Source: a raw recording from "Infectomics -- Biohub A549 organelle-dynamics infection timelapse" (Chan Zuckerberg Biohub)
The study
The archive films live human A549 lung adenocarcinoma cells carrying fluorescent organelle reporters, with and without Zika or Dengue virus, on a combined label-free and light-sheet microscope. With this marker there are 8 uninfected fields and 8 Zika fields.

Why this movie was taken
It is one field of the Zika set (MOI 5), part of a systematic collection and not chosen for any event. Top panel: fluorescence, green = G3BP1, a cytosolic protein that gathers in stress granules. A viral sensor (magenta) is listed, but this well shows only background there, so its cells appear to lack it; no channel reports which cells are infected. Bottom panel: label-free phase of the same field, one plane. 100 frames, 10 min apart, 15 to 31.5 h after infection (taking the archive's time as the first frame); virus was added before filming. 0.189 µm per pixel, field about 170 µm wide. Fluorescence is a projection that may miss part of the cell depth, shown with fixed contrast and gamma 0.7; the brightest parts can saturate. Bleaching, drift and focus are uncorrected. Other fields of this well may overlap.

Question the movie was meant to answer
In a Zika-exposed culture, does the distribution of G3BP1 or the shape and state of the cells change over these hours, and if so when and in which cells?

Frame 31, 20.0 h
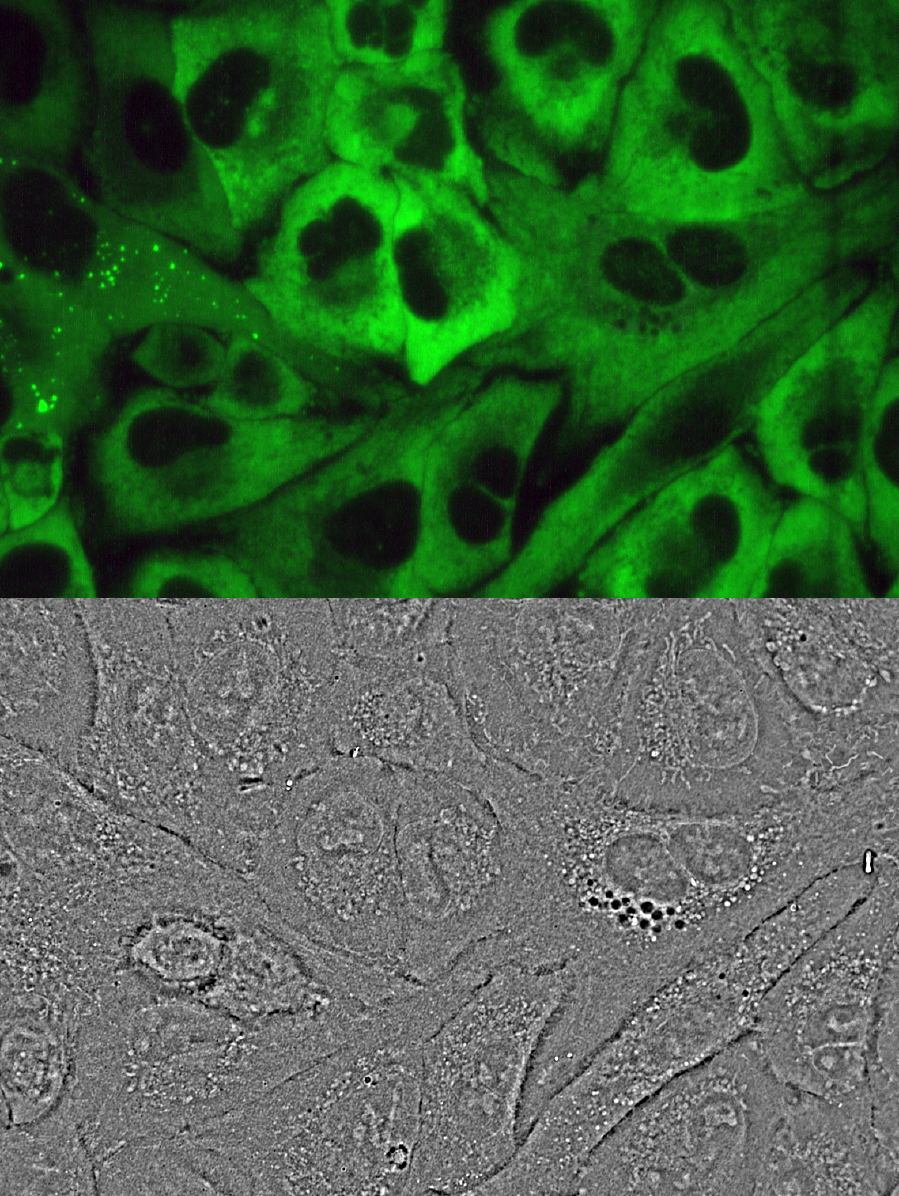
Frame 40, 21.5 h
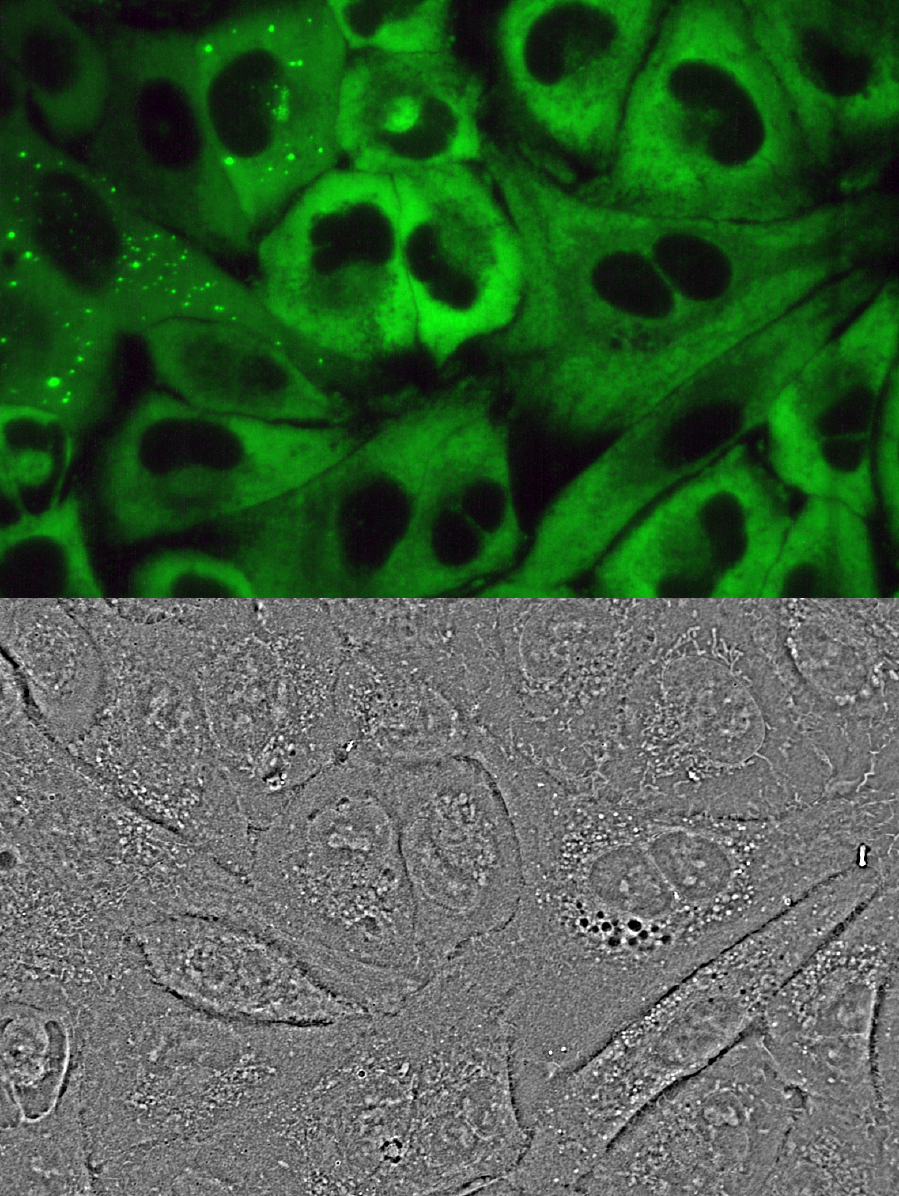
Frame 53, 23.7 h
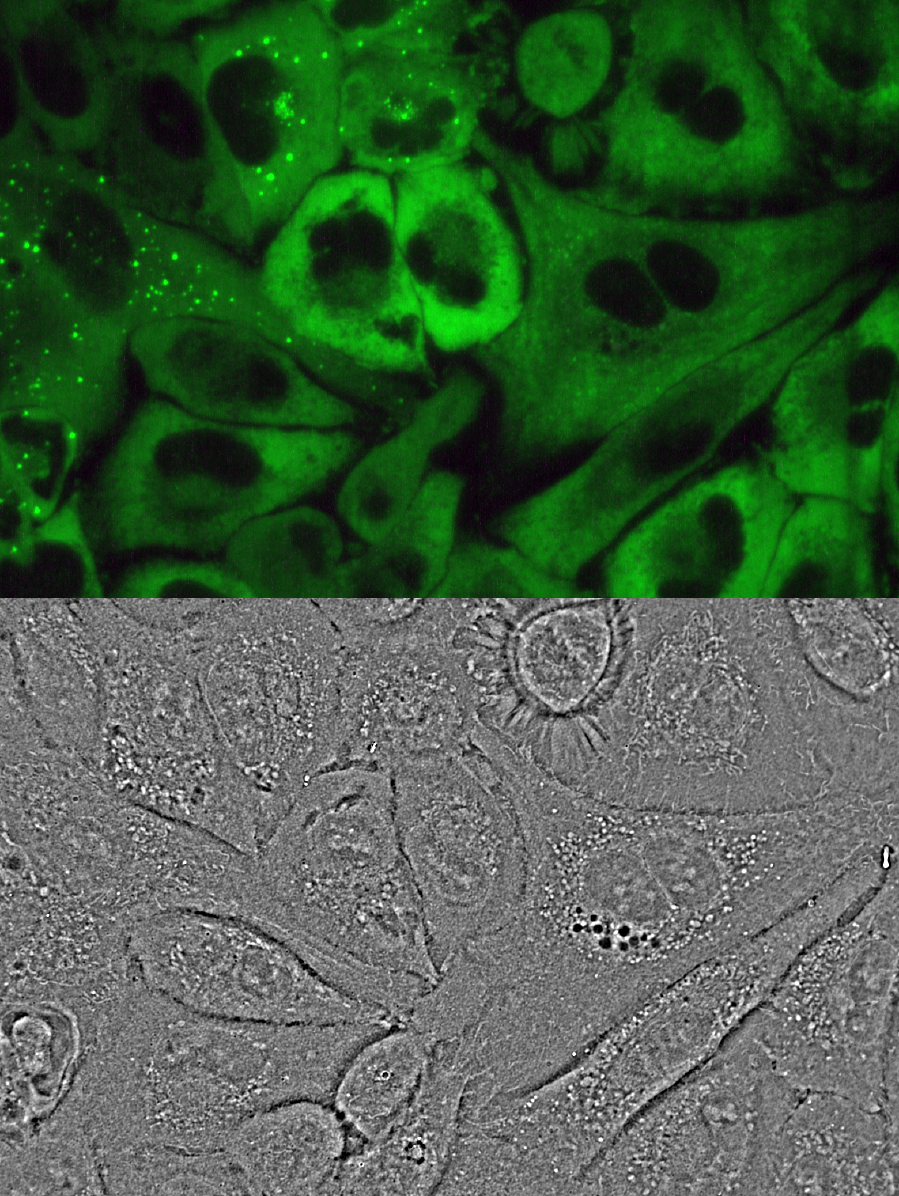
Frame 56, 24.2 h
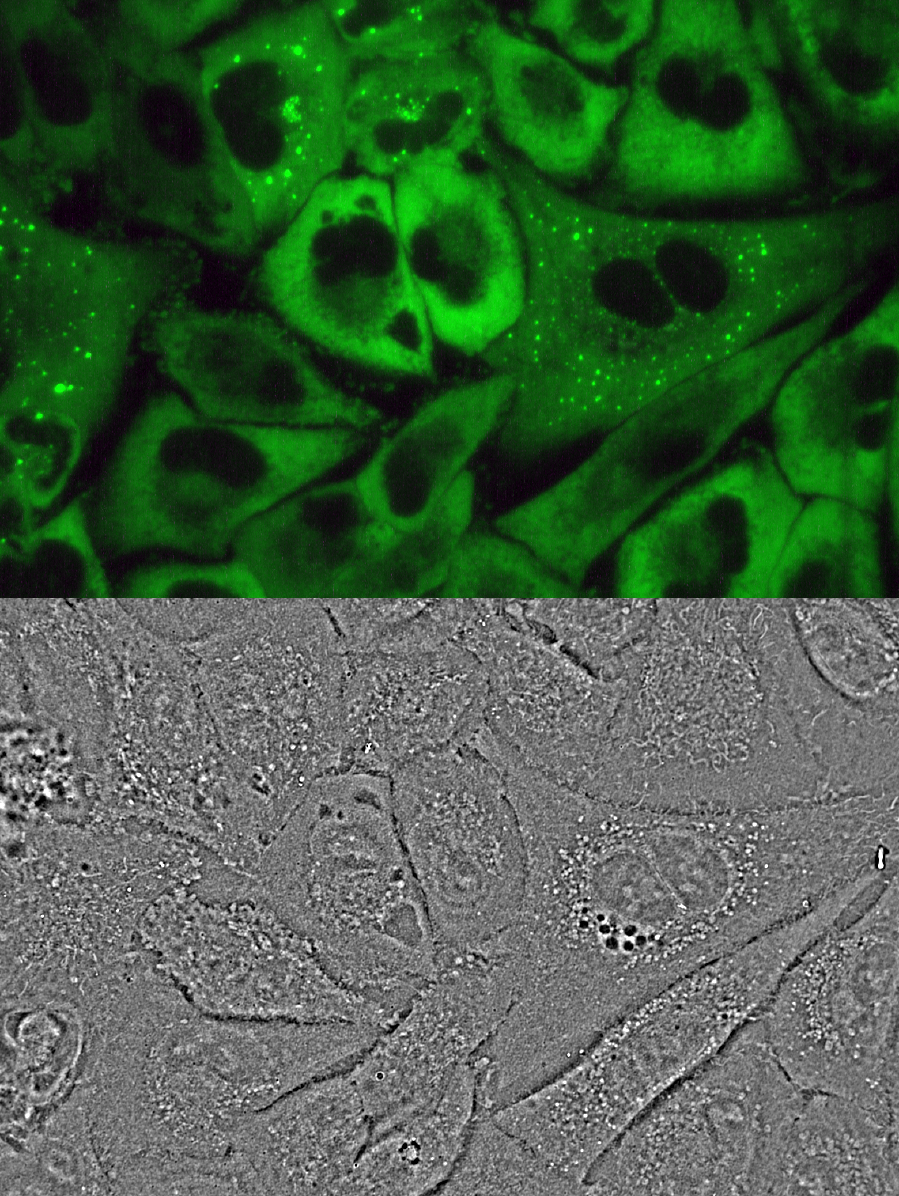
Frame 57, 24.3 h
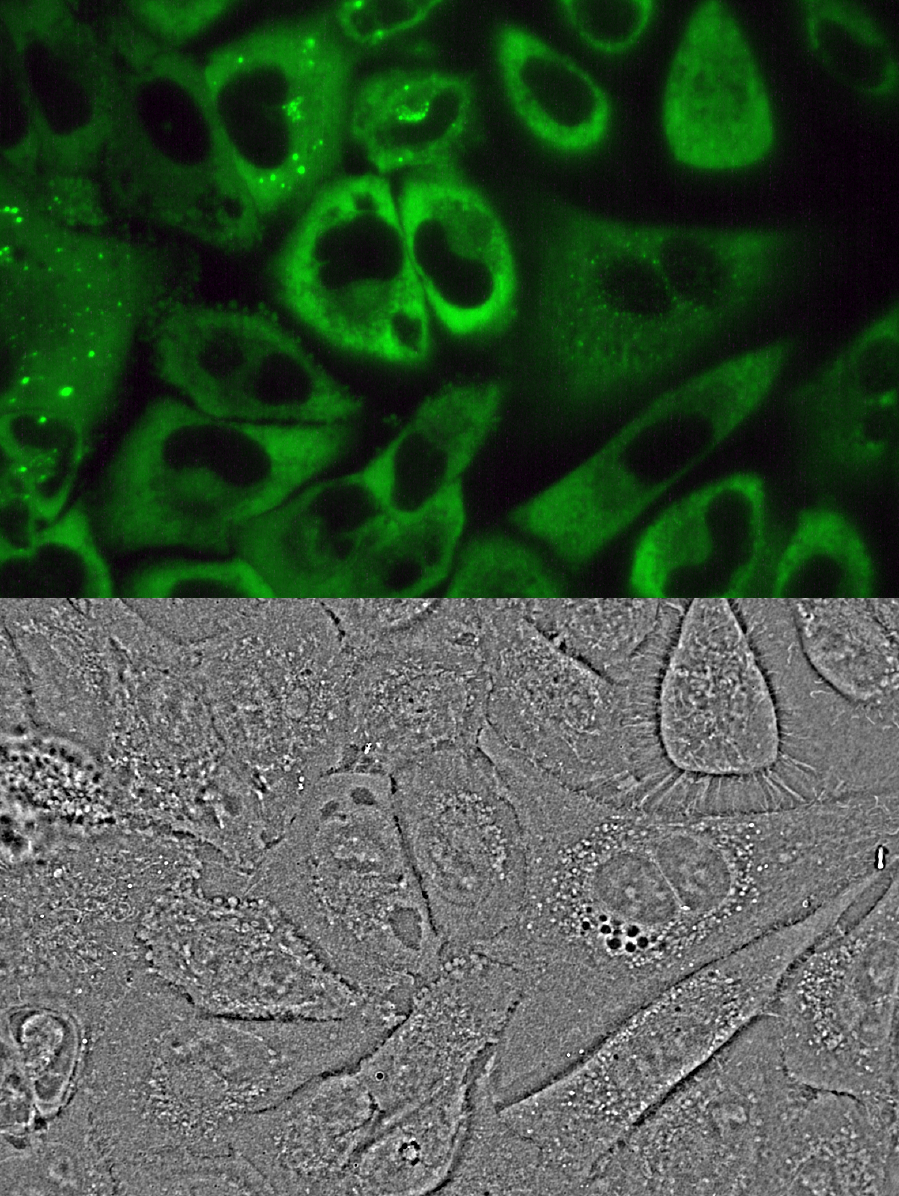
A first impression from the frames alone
A compact G3BP1 mass forms beside the nucleus before granules scatter through the cell. Frames: the third cell gathers G3BP1 beside its nucleus at about 20 h, before granules across its cytoplasm at 20.8 h. The fourth cell holds a dense mass in its nuclear hollow until granules appear at 21.8 h, and the mass then breaks into puncta. Known: stress granules usually nucleate at many cytoplasmic sites, and Zika replicates on remodelled perinuclear ER. Inference: condensation may start at one privileged place, such as a replication zone or centrosomal region, and be released later. One cell below the spindle cell kept a similar mass without granules, so the mass is not sufficient.

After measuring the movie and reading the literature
Stress protein pools beside nucleus, before or after granules
In cells of a Zika-exposed culture a stress-granule protein pools in one spot beside the nucleus; of six cells measured, three had the pool before granules appeared through the cell and lost some or much of its brightness at that point, and three had the granules first and the pool later.

What cannot be tested comes first. No channel marks infection in this well, and nothing marks ER, viral RNA or centrosome. The films cannot show whether protein moves between places, and 10-minute sampling hides fast events.

G3BP1 is normally spread through the cytoplasm and gathers into many stress granules when translation stops. The first reader saw it collect beside the nucleus before granules appeared. In both named cells this is real. The third cell's pocket rises from 0.41 to 1.53 times its cytoplasm by frame 34; granules are present at 36. The fourth rises from 0.59 to 1.80 by frame 40; granules appear at 42, and the mass is 1.18 at 44 and breaking into puncta.

It repeats. All three other Zika movies have such masses; two uninfected movies, both from one well, have none, and 0 of 48 control candidates looks like one on unblinded review. The detector's raw counts do not separate the groups.

The order is not fixed. Of six traced cells, three have the mass first and three the granules first. In the mass-first three the mass falls around granule onset, although one was already declining. In the granule-first three a mass grows later, to 4.0, 5.2 and 2.35 times cytoplasm. By eye, three more cells are mass-first. A mass is therefore not needed for granules, and granules appear across the cell between two frames with no visible spread. Seeding at one privileged site is not supported, though a quicker spread is not excluded.

I read the mass as a pool separate from stress granules, probably the Zika replication and assembly zone (about 55%). A stressed centrosomal or Golgi pocket is the main rival; no stressed uninfected control exists. Reversible exchange goes further than the data. In two mass-first cells the mass regrows beside persisting granules, in the C2 cell both coexist and then vanish, granule counts do not fall as masses grow, and no cell completes a cycle.

Could the projection have produced it? It may miss depth, so a mass could rise into view, and ratios depend on hand-placed boxes and on falling cytoplasm. Enrichment of 1.5 to 5 times and conversion to puncta in an unchanged outline make this unlikely for the traced cells, but there is no stack or volume marker.

The end state is known: G3BP1 colocalises with Zika dsRNA in fixed cells (PMC6613768), and Zika gathers ER beside the nucleus in live cells (PMC10754076). One A549 study found no such G3BP1 enrichment (PMC10830107). Hou 2017 could not be opened. What remains new is the live sequence, in both orders. Live G3BP1 with an ER or NS marker at one-minute intervals would decide it.

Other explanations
1. Seeding and release from the mass (about 15%). For: mass first in 3 of 6 traced cells, and in three more by eye. Against: 3 of 6 are granule-first; no spread seen. A spread faster than 10 min is untested.
2. Centrosomal, aggresomal or Golgi pocket in stressed or dying cells, no replication site (about 25%). For: position in the nuclear hollow; both granule-first cells of B_2_001001 later vacuolate or retract. Against: 0 of 2 uninfected fields. A stressed uninfected control does not exist here, so this is open.
3. Thickness, focus or projection (about 5% for the traced cells; likelier for fainter pockets). Against: enrichment to 1.5-5 times cytoplasm, puncta within one or two frames with cell outline unchanged, no matching feature in single-plane phase. No stack or volume marker, so not excluded.
4. Reporter overexpression. Similarly or more bright uninfected reporter cells lack masses, so not sufficient alone; it may exaggerate the mass.

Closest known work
Nearest: PMC6613768 (passages opened; Bonenfant 2019). G3BP1, diffuse in mock cells, strongly colocalises with dsRNA and partly with NS5 in Zika cells and is in replication complexes. Same: redistribution of G3BP1 in Zika infection. Differs: fixed cells, arsenite-induced granules, no order of events. Left as new: the order in single live cells, in both directions, and the break-up of the mass at granule onset.
- PMC10754076 (passages opened): live ER imaging shows Zika forming large perinuclear main replication compartments. Same: place. Differs: no hit for G3BP or stress granule.
- PMC10830107 (section opened): A549 RL-KO, Zika 24 h; 10% of infected cells have granules; G3BP1 not enriched in replication organelles. Same: cell type, spontaneous granules. Differs: fixed, and conflicts with my reading of the mass.
- PMC8857493 (passages opened): NS4B-VCP-NPL4 disassembles granules; G3BP puncta overlap dsRNA beside convoluted membrane. Differs: JEV/DENV in the passages read, fixed cells.
- PMC11962251 (passages opened): review; flaviviruses take G3BP1 from disassembled granules to replication sites.
- PMC5533921 (Hou 2017): not available, so it could contain closer images.
- PMC11236161 and PMC13387004: abstracts only.

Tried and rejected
- First blob detector: far too permissive (87 and 100 tracks in two Zika movies); discarded.
- Second detector: 34, 41, 22, 49 tracks in Zika movies, 22 and 26 in controls. Its raw counts do not separate infected from control reliably (22 in one of each); only visual review does, and that was not blinded. 96 of the 146 infected candidates were displayed.
- First traces had neighbours in the cytoplasm window; replaced by own-cell boxes.
- Smoothing of the mass in the B_2_001001 left cell (relative texture 0.14 to 0.03): withdrawn as a measurement. Multiplied back by brightness it is unchanged (about 0.014), so brightening alone explains the fall.
- Loss of granules as the mass grows: counts do not show it. B_2_001001 left rises 18 to 52 (dim-cell noise), the upper cell stays 19-32 until frame 68, and the C2 cell stays 37-40 through frame 34. It rests on images in checks only.
- Cytoplasm depletion at onset is clear in the fourth cell only (0.51 to 0.27); B_2_001000 changes little (0.38 to 0.33) and the C2 cell shows none (0.12 to 0.14). In the B_2_001001 upper cell the fall 0.12 to 0.08 inflates its ratios and lies next to the focus loss at frame 57.
- C_2_001000 frame 36 is dim (0.07 against 0.15); its 3.74 is not used.

